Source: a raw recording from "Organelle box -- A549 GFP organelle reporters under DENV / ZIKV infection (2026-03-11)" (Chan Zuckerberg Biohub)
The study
Live A549 human lung adenocarcinoma cells, each well carrying one GFP-tagged organelle marker, are imaged on a spinning-disk confocal in two uninfected control wells, a Dengue-virus well and a Zika-virus well. Filming began a few hours after virus was added to the infected wells; the dose is not given.

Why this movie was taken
It is one of 18 uninfected control fields for this marker (wells A1 and B1; this one is B1), for comparison with 9 Dengue and 9 Zika fields. Left panel: GFP-tagged MAP1LC3B, a marker for autophagosomes, as a maximum projection that may not span the cells' whole depth. Right panel: label-free phase of the same field, one plane. There is no nuclear, membrane or infection channel. There are only 4 frames, at 0, 6, 12 and 18 h after the first, so cells can move, divide or detach unseen between them. Scale 0.353 µm per pixel. Fluorescence is reduced in size, with fixed contrast and gamma 0.7; the brightest parts can saturate. Bleaching, drift and focus are not corrected. Fields of one well may overlap and are not independent replicates. The field was not chosen for any event.

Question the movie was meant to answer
Without virus, how do the MAP1LC3B signal and the cells' number, shape and arrangement compare across the four time points, if they change at all?

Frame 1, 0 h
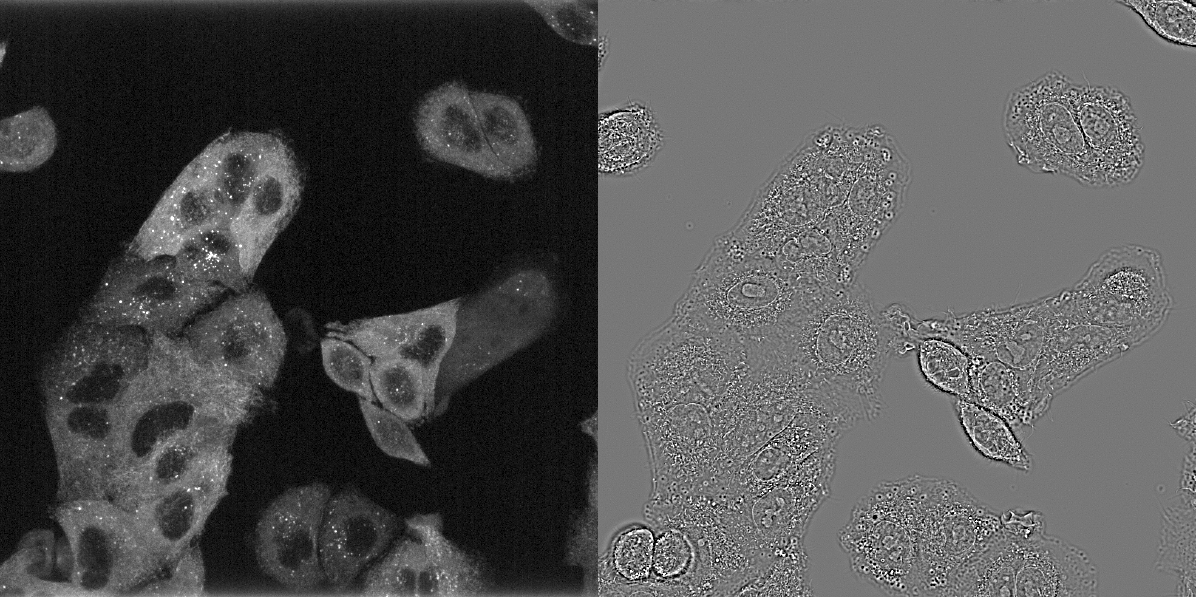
These A549 lung epithelial cells are running basal autophagy without virus. LC3B normally exists as a soluble pool until it is conjugated to phosphatidylethanolamine on forming autophagosomes, which engulf cytoplasm and fuse with lysosomes. Diffuse GFP-MAP1LC3B therefore mostly reports the unconjugated pool, and puncta report probable autophagosomes, although some could be protein aggregates. Puncta number reflects the balance of formation and clearance, so a single time point cannot give flux. Dengue and Zika are known to alter autophagy; this field shows what growth and time in culture do alone.

At the start, most marker is diffuse in the cytoplasm and lower in the nuclei. Many cells carry scattered puncta, and a few hold dense clusters beside the nucleus, where autophagosomes commonly gather before meeting lysosomes. Neighbours differ in both diffuse signal and puncta, probably through unequal expression and autophagic state.

The cells form one large elongated island and several smaller groups, with open substrate left to colonise. Most are well spread, with thin margins and visible nucleoli in phase. A few are compact, and two tightly apposed round cells at the large island's lower end may be recent daughters, though their division was not filmed.

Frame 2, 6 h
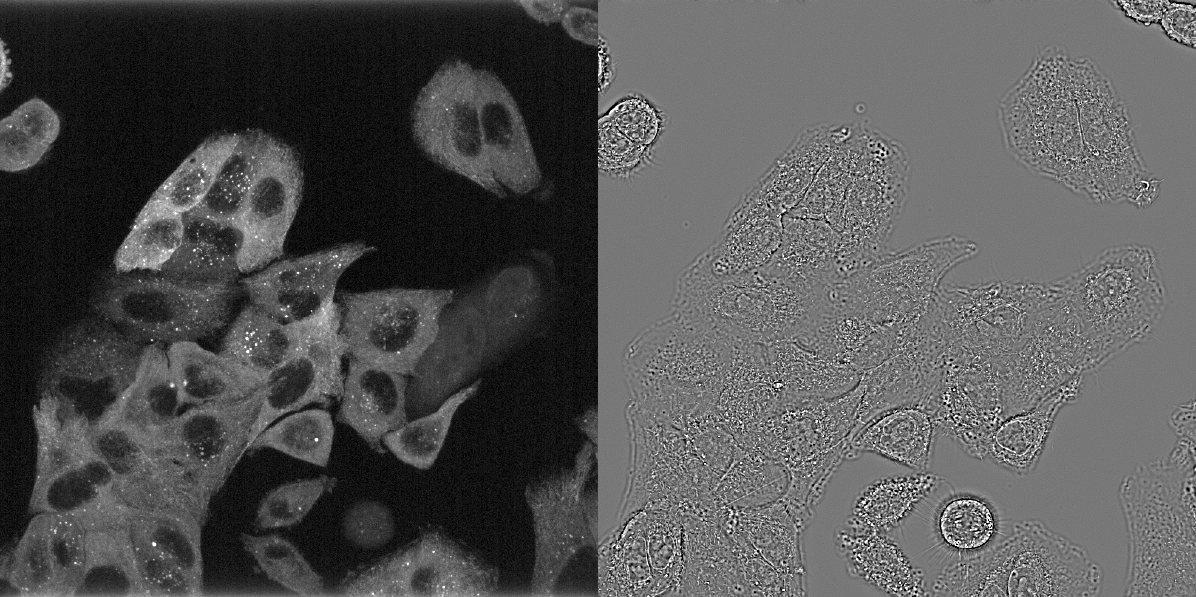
The cells are closing open substrate by spreading and migrating, so the large island has met the small central group and the two now form one continuous sheet; cells cover about 58% of the field, up from 48%. Cells along the junction are angular, with pointed protrusions and tapered edges, as expected of epithelial cells crawling while holding onto neighbours. Division probably adds cells too: at the island's upper end, two compact bright cells with a border between them lie where one bright cell with a single nucleus lay. The tightly apposed round pair at the lower end has flattened into two adjoining cells, which fits daughters respreading after mitosis. In the group below, the two spread cells have given way to two compact cells and a round, refractile one with dim marker and no dark nucleus. Retraction fibres still tie that round cell to the substrate, so it is probably in mitosis; early detachment or death is less likely.

Autophagy remains at a basal, uneven level. The dense cluster in the upper island has loosened into scattered puncta in what looks like the same cell, while other cells carry scattered puncta or a few large ones. This suggests local turnover or redistribution of autophagosomes, with no clear shift across the field.

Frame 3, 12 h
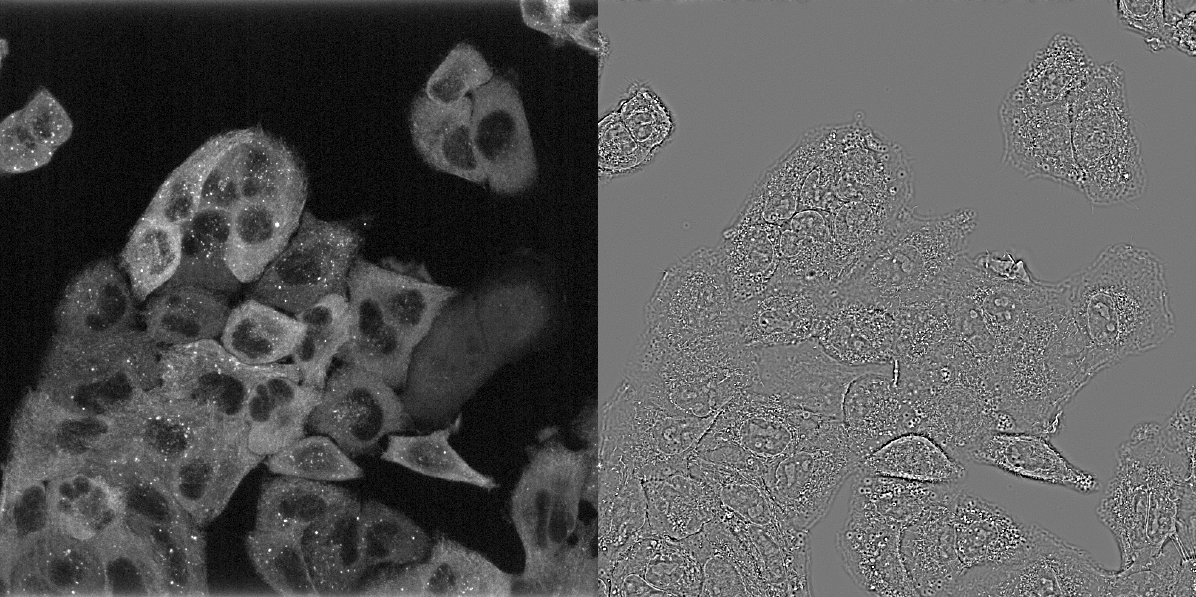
The uninfected cells are still growing and packing together, and the sheet has expanded outward at its lower left while the cells below have joined into a broader, flatter group that nearly meets it. The round cell there is gone, and spread cells with distinct nuclei occupy its place. This favours mitosis followed by respreading over death, although it was not tracked. The separate upper-right island now shows three nuclei instead of two, probably through division, because its area and total marker have risen by only about a tenth; an arriving cell would probably have added more. The two compact, phase-bright cells at the sheet's lower edge remain so, one with drawn-out tips, consistent with loosely spread cells retracting or migrating.

Several cells show lobed or multiple dark compartments excluding the marker, including a three-lobed one in mid-sheet and a rosette in a lower-left cell. Phase shows no large refractile vacuoles there, although it resolves small vesicles elsewhere, which favours misshapen nuclei, perhaps left by faulty mitosis. Without a nuclear channel this is not proven.

Autophagosomes keep turning over or redistributing: the large puncta in one central cell are no longer evident, while a mid-sheet cell carries puncta around its nucleus, much as one there did before. No field-wide rise or fall is clear.

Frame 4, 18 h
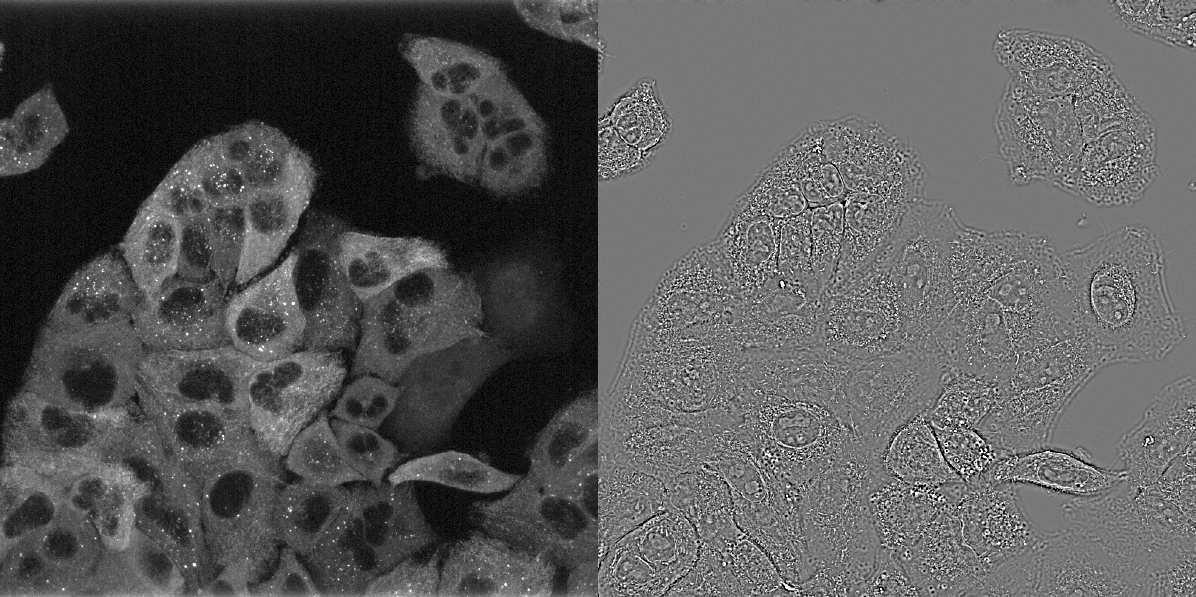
The uninfected cells keep filling substrate but are not yet confluent: they cover about 70% of the field, and open ground remains around the upper islands. A large spread cell with one oval nucleus now fills the gap below the sheet, so the sheet and lower group have joined. The spindle-shaped cell stays bright and elongated, stretched across the shrinking gap to the right-hand group; its body has shifted little, so active migration is uncertain. Beside it, two small cells with similar diffuse marker and small multiple nuclear compartments occupy roughly the place of one larger cell and are probably its daughters. At the sheet's upper end, two narrow dim cells likewise lie side by side where one dim cell lay. No division was filmed.

The three-lobed cell in mid-sheet appears to have kept its lobes for six hours, favouring a stably misshapen nucleus over transient vacuoles. In the upper-right island, the cell that had one smooth nucleus is now two cells with a border between them, each with several dark compartments. It probably divided, leaving lobed or fragmented daughter nuclei; its neighbours' nuclei are lobed too. Phase shows no clear vacuoles in these places, though DNA is not labelled.

Autophagy still looks basal and uneven. A mid-sheet cell keeps perinuclear puncta, the probable daughters have few, and cells at the sheet's upper end carry many small ones. Growth and crowding bring no marked field-wide shift in LC3B puncta, although flux could change unseen.

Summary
These A549 cells use basal autophagy to recycle cytoplasm while they multiply and spread over open substrate. Soluble LC3B gives the diffuse GFP signal. LC3B conjugated to lipid on autophagosome membranes probably gives the puncta, which are made and cleared continuously.

At 0 h the cells form a large island and smaller groups, with open substrate between them. Most marker is diffuse, and a few cells hold dense perinuclear clusters of puncta. By 6 h the large island and central group have joined, the dense upper-island cluster has loosened into scattered puncta, and one cell is rounded, probably in mitosis. By 12 h the sheet has expanded at its lower left and spread cells occupy the round cell's place. By 18 h the sheet and lower group are continuous, and the sheet's upper end and the separate upper-right island hold more, smaller cells, probably through divisions that were not filmed. Lobed or multiple marker-excluding compartments become common at 12 and 18 h. Puncta change from cell to cell throughout, without a shared trend.

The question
The movie answers this partly. Cell growth is clear: cells cover about 48, 58, 65 and 70% of the field at the four times, visible nuclei rise from roughly 30 to more than 45, and groups merge at 6 and 18 h. Immigration and multilobed nuclei prevent an exact count. Spread, separated groups become a more crowded sheet, while a few cells at its edge are compact or spindle-shaped from the start. LC3B stays mostly diffuse, and its mean level in cells is flat, within about 3%. Bright puncta increase in total as cell area grows, but their density drifts slightly down, from about 26 to 21 per 1000 µm². Two other control fields, one from this well and one from the other, went from 24 to 25 and from 29 to 23, so no consistent trend is shown. Saturation is negligible, but the count misses faint puncta, and bleaching and focus are uncorrected. Four frames cannot follow autophagosomes or measure flux.

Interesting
1. Lobed or multiple marker-excluding compartments are much more evident at 12 and 18 h than at 0 h, and a second field of this well also shows them from 6 h. Phase shows no large vacuoles in their place, so they are probably misshapen nuclei. Faulty mitosis could produce them: in other cells, slipping out of mitosis deforms nuclei (PMC13672370), and strong illumination disturbs mitosis (PMC10620154). I am confident of the appearance, fairly confident that it is nuclear, and unsure of the cause. DNA and lamin labels, frequent imaging and unilluminated wells would test it.

2. Two cells at the right edge of the central group stay dim at every time point, at about half the signal of bright neighbours, and their nuclei hardly stand out from the cytoplasm. They probably express little reporter, so that background light makes up much of their signal. Phase shows them well spread, with clear nucleoli, so lying outside the projected depth is a less likely explanation. I am fairly sure the difference persists, though cell identity was not tracked. A constitutive second reporter and endogenous LC3B staining would separate expression from autophagic state.

3. The round cell at 6 h shows only a few faint puncta. Autophagosome synthesis is repressed at the onset of mitosis in other human cells, but LC3 is a poor readout over so brief a stage (PMC7138195), and this cell's height may hide puncta. My confidence is low. A chromatin marker, full-depth imaging and a short-lived marker of autophagosome initiation would test it.

